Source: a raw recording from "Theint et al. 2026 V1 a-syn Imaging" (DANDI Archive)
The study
The authors inject primary visual cortex (V1) of Thy1-jRGECO1a mice with alpha-synuclein pre-formed fibrils, which seed aggregates, or a control solution. They image the awake mice through a cranial window over the following months, to test how cortical alpha-synuclein pathology affects spontaneous and visually evoked neuronal activity.

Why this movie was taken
It is one of many recordings, not chosen for what it shows, and may be uneventful. Mouse 122, awake and head-fixed before a black screen, 8 months after injection; the file does not say whether fibrils or control were injected. Two-photon imaging, upper layers of V1, 103 µm deep. The red calcium indicator jRGECO1a brightens in neurons and their processes when they fire; aggregates are not reported. Left: fluorescence, fixed contrast. Right: rise above baseline (dF/F against each pixel's 30th percentile in this clip), 0% black to +60% white, smoothed, dim pixels damped; faint flickering grain is photon noise. It is an excerpt of a 3000-frame recording: 150 frames over 59.6 s, each averaging 4 raw frames taken at 10 Hz (0.4 s per frame), so fast events are blurred. Frames are rigidly aligned; motion in depth remains and bleaching is uncorrected. Pixels 1.1 µm; orientation may be rotated or mirrored.

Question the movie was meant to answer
Without a visual stimulus, does fluorescence in this field change over the minute, and if so where, when and how strongly?

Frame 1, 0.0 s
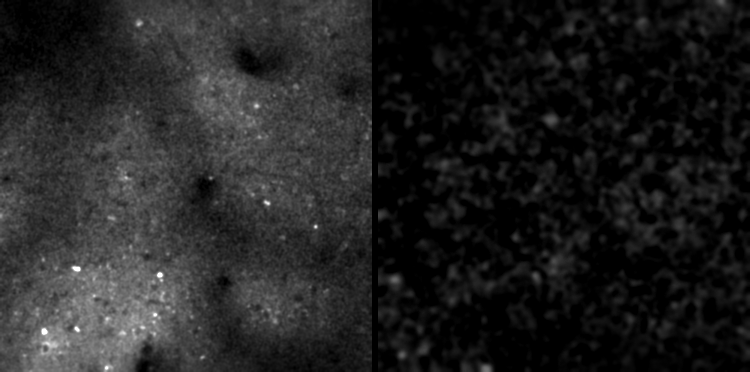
The field is a patch of superficial V1 about 0.4 mm across, probably layer 1 or its border with layer 2, where apical dendritic tufts of deeper pyramidal cells mingle with local and long-range axons. jRGECO1a forms a diffuse, grainy neuropil with no clearly outlined cell bodies, so most of the signal probably pools many fine processes. Thy1 drives the indicator mostly in projection neurons and generally not in GABAergic cells (PMC6181368). The dark patches and bands are probably blood vessels and their shadows, since vessels lack indicator and absorb light. The sharp bright puncta are most likely jRGECO1a stored in lysosomes, which is bright but responds little to calcium (PMC4846379), though lipofuscin is possible; brightness alone does not make them active or identify them as aggregates.

When neurons spike or dendrites receive strong input, calcium enters and jRGECO1a brightens within tens of milliseconds. In Thy1-jRGECO1a visual cortex it then halves in about 0.11-0.18 s (PMC6181368), so a signal can vanish between two of these 0.4 s frames. In awake cortex, such activity continues without visual input, shaped by recurrent circuits and by arousal and movement. The recording asks how much of it appears here; with the injection unknown, it cannot by itself show an effect of alpha-synuclein.

At this moment the tissue is near its baseline: the dF/F map holds only low, scattered grain, with a few weak focal spots near the noise, and no coordinated neuropil rise or convincing active cell.

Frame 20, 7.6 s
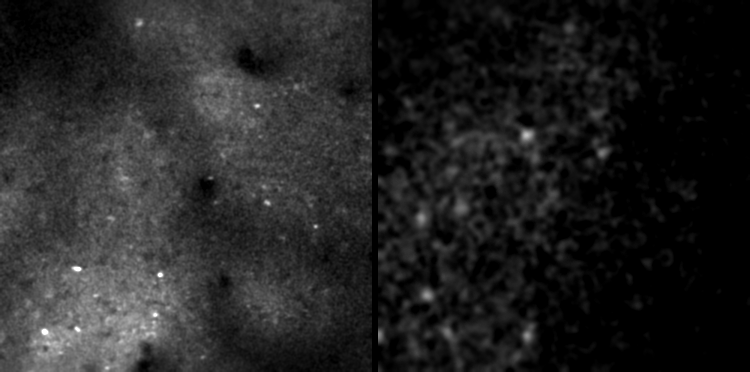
The neuropil became intermittently active over this interval, and single cells fired briefly within it. Neuropil jRGECO1a sank to about 7% below baseline at 2.8 s, jumped by some 10 points by 3.2 s, peaked near 4.0 s and largely subsided by 5.2 s, least in the upper region opposite the bright neuropil patch. The stable bright puncta did not follow, so changed illumination or absorption is unlikely. A shared volley of synaptic input or spiking in many axons and dendrites fits better, perhaps linked to arousal or movement, which are not recorded here.

Focal signals are stronger, at tens of percent. At 1.2 s a ring-shaped soma in the small neuropil patch beyond the lower vessel rose about 40% above its surroundings and was gone by 1.6 s; a spot at the field's edge peaked with it. Several compact spots accompanied the volley at 3.2-4.8 s, on the ridge's flank, near the bright patch and beside the lowest vessel. A small body on the ridge was raised from 6.0 to 6.8 s and lost by 7.2 s.

By 7.6 s one half is raised and the other below baseline. The tissue's fine structure is disturbed at 6.8-7.2 s and the bright puncta dim at 7.2 s, so movement could explain part of that contrast.

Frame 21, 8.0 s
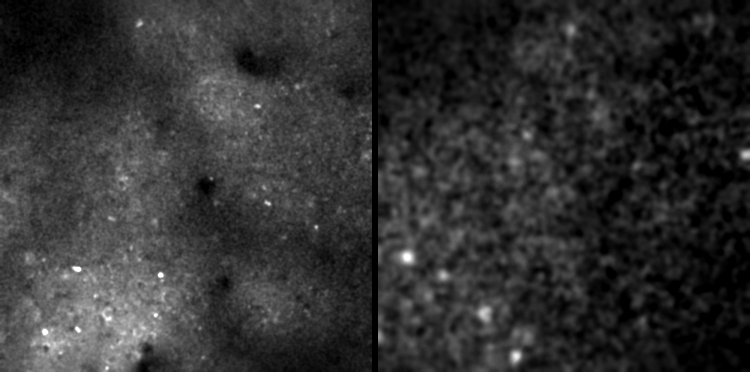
The neuropil probably received a shared volley here, and several cells fired with it. Within 0.4 s neuropil jRGECO1a rose by about 7 points across the whole field, to 12-13% above baseline beside the bright patch and about 3-5% on the opposite side. The dark side recovered, but the contrast between the halves remained. The fine structure of the tissue was most disturbed at 7.2 s and had already partly recovered, with the bright puncta back to full brightness. Movement therefore explains this step less well than it might explain the contrast at 7.6 s, though it is not excluded.

The spots raised at 7.6 s faded while others appeared elsewhere. The strongest, nearly 50% above its surroundings, is a compact body at the upper margin of the bright patch; weaker ones lie at the far edge, beside the lowest vessel and in the bright patch. The last coincides with a ring roughly 10 µm across, which fits a small soma whose nucleus excludes the indicator, near the layer 1/2 border. Calcium can brighten the indicator this fast, and their coincidence with the neuropil rise would suit shared drive, but one frame cannot exclude movement.

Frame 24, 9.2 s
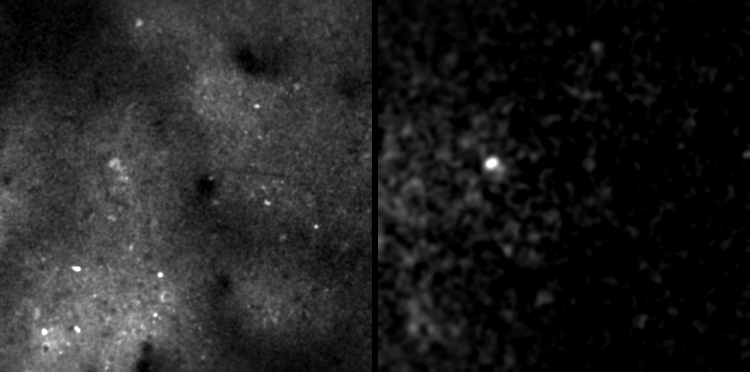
A small soma on the neuropil ridge fired at the end of this interval, while the surrounding neuropil fell back. Its jRGECO1a signal was near background at 8.8 s and about 65% above its surroundings by 9.2 s, in a body roughly 10 µm across with a darker centre. The same place was raised at 6.0-6.8 s, so this is probably a repeat by one cell. A weaker spot at 8.4 s lay about 23 µm away, so it was probably a different structure.

Other cells flickered from frame to frame. The body at the upper margin of the bright patch dropped sharply at 8.4 s and returned at 8.8 s in the same place; the ring in the bright patch lasted until 8.4 s, and another soma, about 70 µm from it, appeared weakly at 8.8 s, as did one in the small patch beyond the lower vessel. Such flicker is expected of an indicator that halves in under 0.2 s in these mice (PMC6181368), so it does not require tissue movement. The neuropil decline left the side away from the bright patch about 3% below baseline, which could be fading shared input; slight residual movement may add to it.

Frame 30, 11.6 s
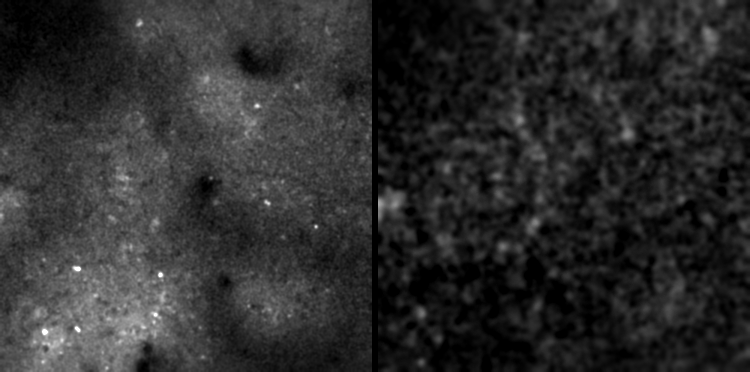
The ridge soma probably fired again, in two further short episodes. Its jRGECO1a signal weakened to about 40% at 9.6 s, shrinking to a small crescent, was nearly gone by 10.0 s, returned to a similar level in the same place at 10.8 s, and was lost again by 11.2 s. The indicator halves in under 0.2 s in Thy1-jRGECO1a mice (PMC6181368), so losses within one frame are compatible with calcium being cleared. The fine structure of the tissue changes little, which favours firing over movement in depth. The crescent fits cytoplasm partly surrounding a nucleus. A ring-like soma in the bright patch, faint at 8.8 s, lit up strongly for the single frame at 10.0 s.

The neuropil fell below baseline across most of the field at 9.6 s, to about -5% on average, then recovered from 10.4 s to about 6% above baseline by 11.6 s, least in the bright patch. The stable bright puncta did not follow this swing, so a change in shared input is the likelier cause, though a depth shift of a micrometre or two cannot be ruled out.

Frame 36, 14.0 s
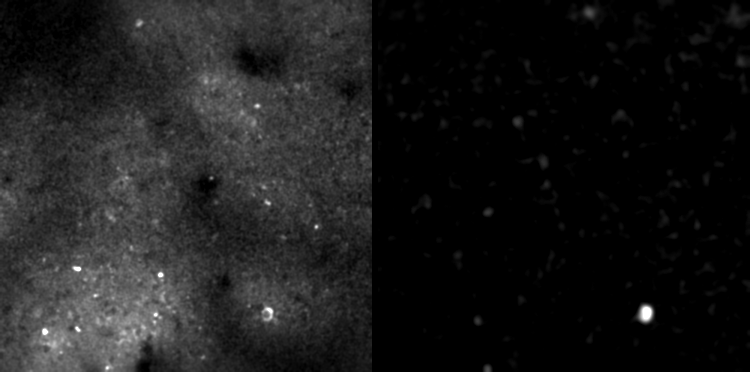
A cell body in the small neuropil patch beyond the lower vessel fired, probably in a burst of spikes. Its jRGECO1a signal emerged at 13.6 s and by 14.0 s formed a bright ring roughly 15 µm across, about 85% above its surroundings and beyond the top of the dF/F scale. The dark centre fits a nucleus excluding the indicator, making this the clearest soma so far, and it lies where a ring flashed at 1.2 s. Nearby bright puncta and the tissue's fine structure stay as they were, and in V1 of awake mice axial motion of a few micrometres changes somata little (PMC7318612). Calcium entry therefore explains the ring better than a soma drifting into focus.

Meanwhile the weak neuropil elevation of about 5% faded from 12.8 s, and by 14.0 s almost the whole field was below baseline. With the puncta unchanged, less shared input is the likely cause. The soma thus fired while its surroundings were quiet.

Earlier, a short oblique row of spots rose at 12.4-12.8 s and faded by 13.2 s, perhaps a dendrite or axon. A spot at the field's edge peaked at 13.2 s.

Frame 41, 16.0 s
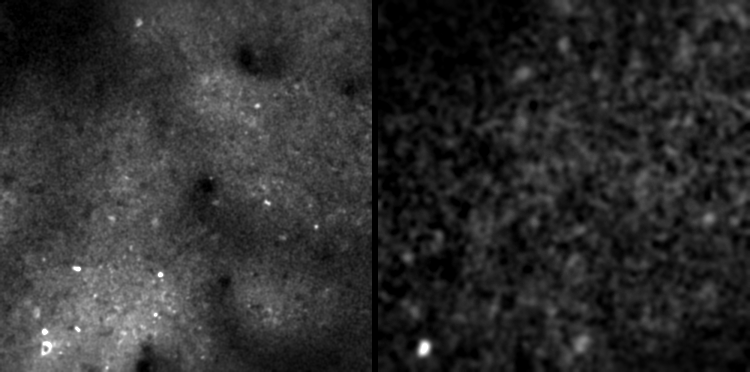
A second neuron, in the bright neuropil patch, fired during this interval. Its jRGECO1a signal was absent at 14.4 s, but by 14.8 s it formed a ring roughly 15 µm across beside two stable puncta, 50-60% above its surroundings. It persisted to 16.0 s, dipping at 15.6 s. The dark hole of its nucleus is already visible at 14.4 s, before the ring lights up, and the puncta do not change. The cell was therefore in the plane all along, and its brightening reports calcium entry.

The first soma stayed bright at 14.4 s, weakened sharply at 14.8 s, returned at 15.2 s and was nearly lost by 16.0 s. The body at the upper margin of the bright patch appeared weakly at 14.8 and 15.6 s and nearly vanished between, out of step with that soma. An indicator that halves in under 0.2 s (PMC6181368) would follow separate bursts in this way, while a shift of the plane should have altered the surrounding structure, which stayed unusually constant.

Neuropil rose from 15.6 s to about 7% above baseline by 16.0 s, mainly away from the darkest corner, and a thin line there may be a neurite. Shared input could explain this.

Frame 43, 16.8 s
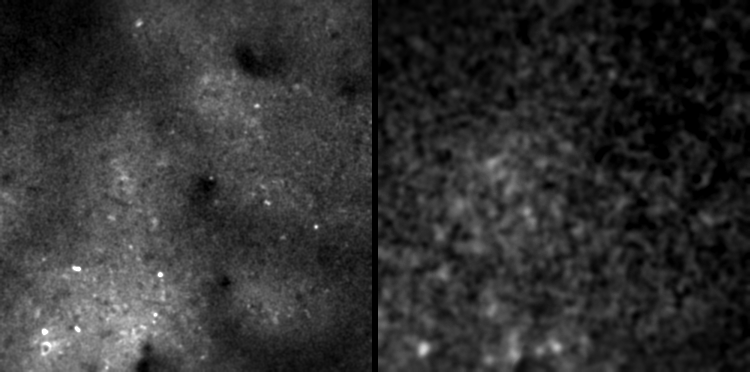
The second soma paused and fired again, while the neuropil reached one of its two strongest elevations so far as a shared event. The soma's jRGECO1a ring fell from near the top of the scale at 16.0 s to a faint outline at 16.4 s, then returned to about 35% above its surroundings at 16.8 s. Its nucleus and the neighbouring puncta stayed in view throughout, and the indicator in these mice halves in under 0.2 s (PMC6181368), so a pause in spiking of a few hundred milliseconds is enough to explain the dip.

As that ring dimmed, two spots and a small ring emerged beside the lowest vessel and in the bright patch, then weakened by 16.8 s. They are probably other cells or thick processes firing with the neuropil.

Neuropil was 7-12% above baseline in every region at 16.4 s. By 16.8 s the rise had become uneven, about 12% on the bright patch's side and up its ridge but only 2-5% in the opposite upper region. The stable puncta and the upper vessel's outline kept their usual appearance, so regional differences in input are more likely than tissue movement.

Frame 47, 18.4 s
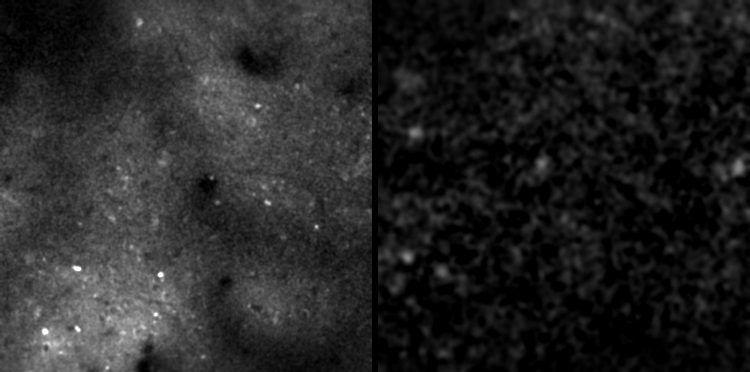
At least two neurons fired in overlapping but separate episodes, followed by a broad neuropil decline. The second soma's jRGECO1a signal recovered to near the top of the scale at 17.2-17.6 s, weakened by 18.0 s and was lost by 18.4 s. The dark hole of its nucleus remains at its position, beside a stable punctum, so the cell stayed in the plane while its calcium fell.

Another compact structure, at the upper margin of the bright patch and probably a soma cut near its edge, rose at 17.2 s, stayed strong through 18.0 s and faded by 18.4 s. It is the body that lit at 8.0 s. A neighbour about 45 µm away brightened mainly at 18.0 s. Because the indicator halves in under 0.2 s in these mice (PMC6181368), signals lasting around a second imply repeated spiking rather than one slow decay. These staggered courses suit separate calcium transients.

Neuropil stayed about 8% above baseline through 17.6 s and fell to about 2% by 18.4 s, near its ordinary level rather than below it. Reduced shared input is the likely cause, since the tissue's fine structure did not change.

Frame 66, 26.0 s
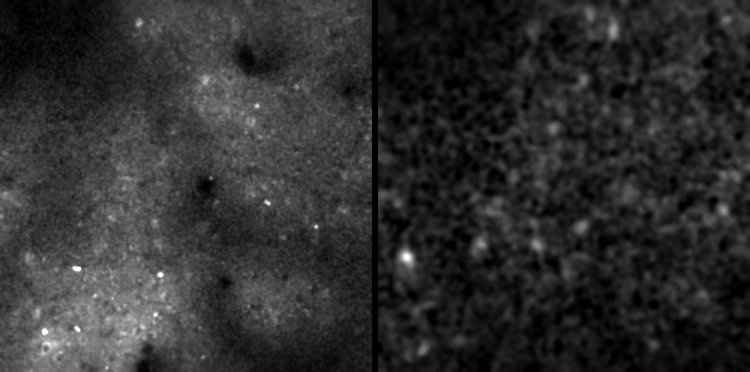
The cell at the upper margin of the bright patch entered its longest active episode so far, among repeated firing by the same few neurons. Its jRGECO1a signal stayed at least 20% above its surroundings in every frame from 22.0 to 26.0 s, with peaks near 65-70% at 22.8, 24.4 and 25.2 s. The indicator halves in under 0.2 s in these mice (PMC6181368), so this is a train of bursts. Its neighbour joined at 22.0-22.8 and 24.4-24.8 s but was silent at 26.0 s, so the two can separate.

The second soma fired at 19.6-20.0 s and in short episodes from 22.0 to 25.2 s, strongest at 23.2 and 24.4 s. A structure beside the lowest vessel rose at 20.8 s, peaked at 21.2 s and lasted to 22.0 s, mostly while the second soma was quiet. Their surroundings did not change with these handovers, so different cells taking turns is more likely than the tissue revisiting particular depths.

Neuropil was about 6% above baseline at 20.4-20.8 s and 22.0-22.4 s, fell by 8 points within 0.4 s to 22.8 s, and was broadly raised again at 26.0 s. The puncta and upper vessel outline keep their usual appearance, favouring changes in shared input.

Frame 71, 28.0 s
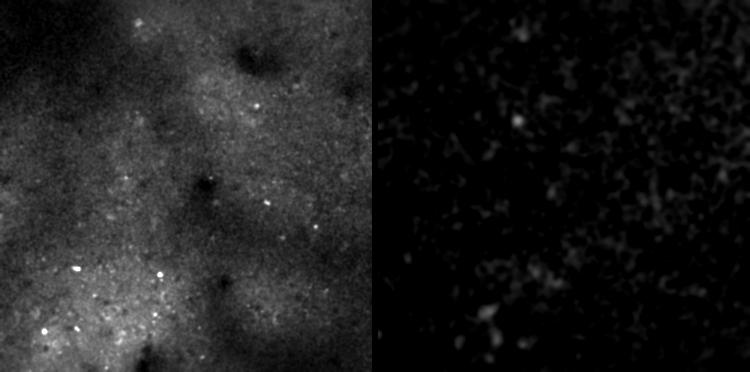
The cell at the upper margin of the bright patch wound down its long episode. Its jRGECO1a signal fades in the same place, about 40% above its surroundings at 26.4 s, weaker at 26.8 s, faint at 27.2-27.6 s and almost gone by 28.0 s. The indicator alone would halve in under 0.2 s in these mice (PMC6181368), so a fall spread over more than a second suggests that spiking continued at a declining rate, or that calcium was cleared slowly after a heavy load.

On the neuropil ridge, an irregular patch about 30 µm long emerged at 26.4 s, peaked at 26.8 s and was largely gone by 27.2 s. It covers the place of the ridge soma, so that cell and nearby neurites could have been active.

The broad neuropil elevation, still about 7% at 26.8 s, declined from 27.2 s, leaving most of the field slightly below baseline by 28.0 s. The structure beside the lowest vessel that was active at 16.4 and 20.8 s stayed dark, and the tissue's fine structure is unchanged, so a loss of shared input is the likely cause. As it fell, a compact spot rose on the upper ridge.

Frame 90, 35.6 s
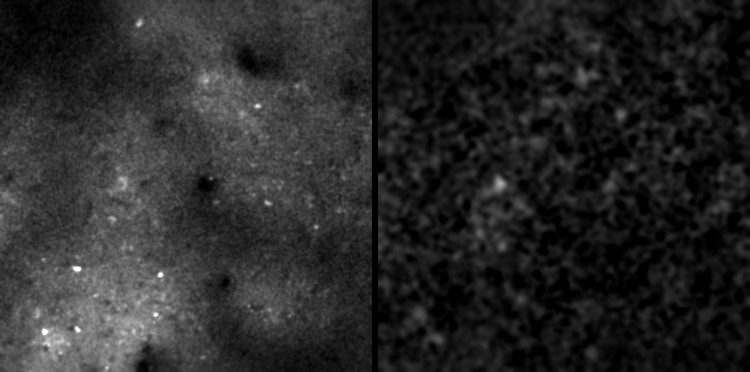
The neuropil probably went through irregular swings of shared activity while individual cells fired only briefly and below their earlier peaks. jRGECO1a was about 5% above baseline everywhere at 29.2 s, then raised mainly on the bright patch's side at 30.4 s. It fell by some 8 points within 0.4 s at 31.2 s, and at 32.0 s lay below baseline nearly throughout. Vessels and bright puncta changed little during that fall, so reduced shared input is the credible cause. Recovery came in steps, brief at 32.8 s, lost again by 34.8 s, and broad by 35.6 s.

A compact spot on the upper ridge, already present at 28.0 s, was strongest at 28.4-29.2 s and gone by 30.4 s. Lasting over a second, it implies several spikes, since the indicator halves in under 0.2 s in these mice (PMC6181368).

The cell at the upper margin of the bright patch was briefly raised at 29.6-30.8 s, and the ridge soma lit at 32.8 s, about 40% above its surroundings. The second soma flickered at 34.4 s. At 35.6 s a loose cluster spanning roughly 80 µm rose on the ridge, perhaps a group of active dendrites or axons.

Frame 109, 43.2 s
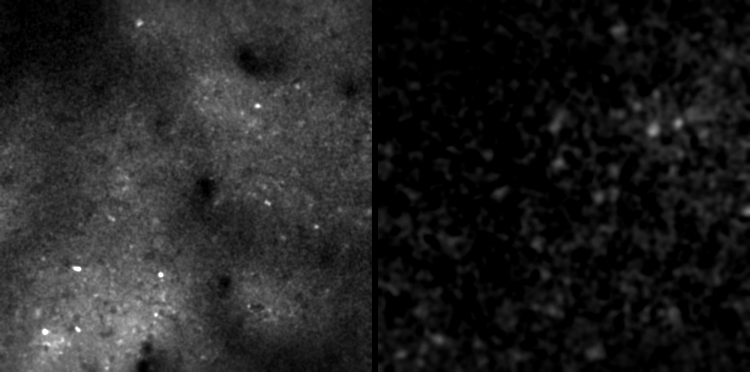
The second soma, in the bright neuropil patch, fired again, and the neuropil later sank to its lowest level so far. The soma's jRGECO1a signal was absent at 36.4 s, formed a clear ring 45-60% above its surroundings from 36.8 to 38.0 s, and was gone by 39.2 s. The small dark hole of its nucleus lies at the same place at 35.6 and 43.2 s beside the stable punctum, so the cell was in the plane even when dim. The soma in the small patch beyond the lower vessel also fired, at 38.0-38.4 s and more weakly at 40.4-40.8 s.

The neuropil followed a different course: about 7% above baseline at 36.8 s, near baseline by 39.2 s, raised at 40.4-40.8 s mainly on the ridge's side, then falling to about 11% below baseline in every region at 42.4 s and recovering within 0.8 s. Bright puncta largely kept their brightness at 42.4 s, so less shared input is plausible. Around 39.6-40.8 s the tissue's fine structure was disturbed, so movement may contribute to that side-to-side switch.

The ridge soma lit at 39.6 s, and a spot farther along the ridge rose at 40.4-40.8 s and persisted to 42.0 s, perhaps an active dendrite or small soma.

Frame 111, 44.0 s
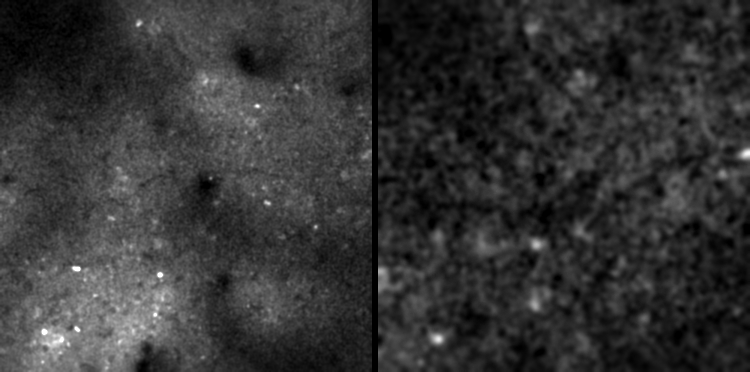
The neuropil rose to one of its strongest shared elevations so far, and a few small structures fired with it. One structure beside the neuropil ridge, faint at 43.2 s, brightened in the same place by 43.6 s to about 35% above its surroundings, as an elongated spot, and was lost by 44.0 s. A thick dendrite or part of a soma would fit, and loss within one frame suits an indicator that halves in under 0.2 s in these mice (PMC6181368).

Neuropil jRGECO1a rose to about 6% above baseline at 43.6 s and about 9% at 44.0 s, between 7 and 12% in every region. The main vessels, bright puncta and fine structure of the tissue changed little over both steps, so shared synaptic input is credible throughout and a shift of the plane is not needed.

At 44.0 s new spots appear in the bright patch beside the second soma, between the patches and at the field's edge, the last nearly 40% above its surroundings. They probably belong to other cells or processes recruited by the same drive. A thin line near the centre may be a neurite.

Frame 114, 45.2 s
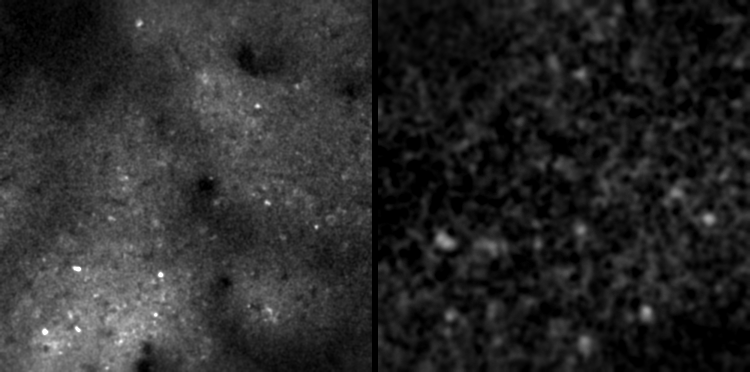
The neuropil elevation eased while several cell-sized structures fired in turn. The weak jRGECO1a rise fell from about 9% above baseline at 44.0 s to about 5% at 45.2 s, and every region was still 3-7% above baseline then. The fine structure of the tissue did not change over the same second, so waning shared input is more credible than refocusing. The spot at the field's edge stayed strong at 44.4 s and faded at 44.8 s.

Near the upper margin of the bright patch, a structure that had stayed faint since 44.0 s brightens in place at 45.2 s, by nearly 30%, into a body roughly 20 µm long. A more diffuse area about 55 µm away is weaker. Both lie tens of micrometres from the pair noted earlier, so the brighter one is probably another cell. The first soma, in the small patch beyond the lower vessel, also begins to rise at 44.8 s and is clearer at 45.2 s.

On the far side of the ridge, a spot about 30% above its surroundings appears at 44.8 s and persists at 45.2 s over a small ring with a dark centre, probably a soma that fired.

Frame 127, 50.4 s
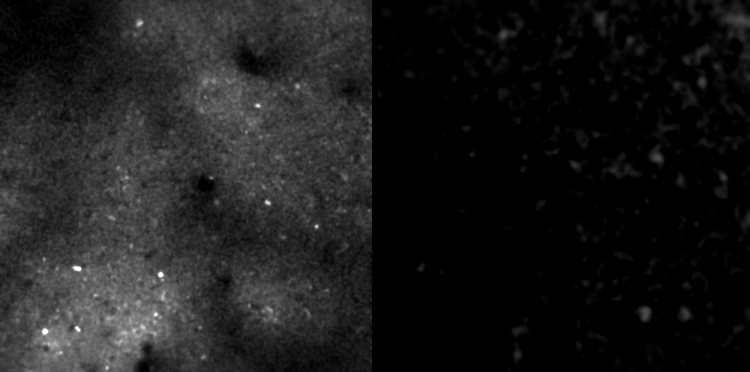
Small groups of neurites and single cells became active in turn, before the neuropil fell again. On the ridge leading from the bright patch, jRGECO1a rose at 46.0 s in a compact cluster, which had become three spots spanning about 50 µm by 46.8 s and was gone by 47.6 s. Branches of one dendrite, or several neighbouring processes, could do this. A stronger spot beside the lower vessel peaked at 46.8 s and was also gone by 47.6 s.

Known cells flickered too: the first soma was still raised at 45.6 s, the second soma flashed at 47.6 s, and the cell at the upper margin of the bright patch at 48.8-49.2 s, each about 30% above its surroundings. Their brevity suits short bursts.

At 49.6 s the neuropil opposite the bright patch was weakly raised, with a slightly brighter cluster roughly 40 µm long. By 50.4 s nearly the whole bright-patch side had fallen 8-9% below baseline, and the field as a whole about 5% below. Puncta and fine structure stayed as before, so loss of shared input is the likely cause. Two compact spots remain in the small patch.

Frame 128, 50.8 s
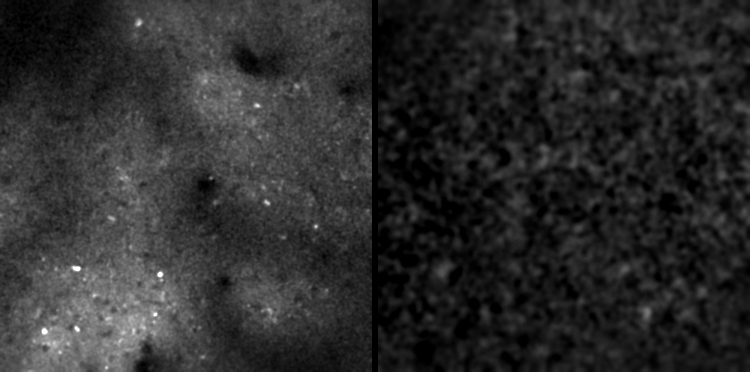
The neuropil received a volley of shared input, one of the two steepest rises so far. jRGECO1a climbed by about 10 points within 0.4 s, from roughly 5% below baseline to 5% above it on average, and 3-9% above it in every region. The bright patch's side, which had been lowest, gained most, so the contrast between the two sides largely vanished. Indicator in many axons and dendrites can rise that fast, and neuropil signals in V1 are known to rise and fall together across wide areas (PMC5519560). The main vessels, bright puncta and fine structure hold as before, which favours calcium entry over a shift to another depth.

The weak focal spots opposite the bright patch are lost in the even rise, and of the two in the small patch only one remains, dimmer, at the first soma. No soma shows a convincing transient, so this volley recruited many fine processes without visibly recruiting the cell bodies in the plane.

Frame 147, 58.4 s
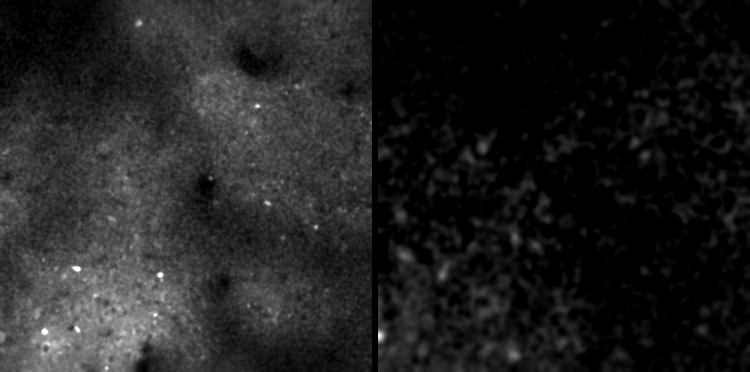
Several known cells fired in turn within a fluctuating neuropil. At 51.2 s neuropil jRGECO1a peaked about 8% above baseline, and the smaller cell near the upper margin of the bright patch rose over 40% above its surroundings. The ridge soma was raised by 35-40% from 51.2 to 52.0 s. The second soma was absent at 52.0 s, faint at 52.8-53.2 s, strong beside the stable punctum at 54.4 s and gone by 55.2 s. The dark hole of its nucleus is still visible there at 58.4 s, so the cell remained in the plane after its calcium fell. The larger cell at the upper margin flashed at 56.8 s.

The neuropil was slightly below baseline over most of the field by 52.4 s, rose broadly by 53.2 s, most strongly opposite the bright patch, with several scattered spots, and fell back by 54.0 s. It rose again to about 6% at 56.4 s. Shared synaptic input fits these swings.

At 58.4 s most tissue is again near or below baseline, except around the bright patch and its ridge. A compact body at the field's edge lights up, probably a cell firing, though it is cut by the border.

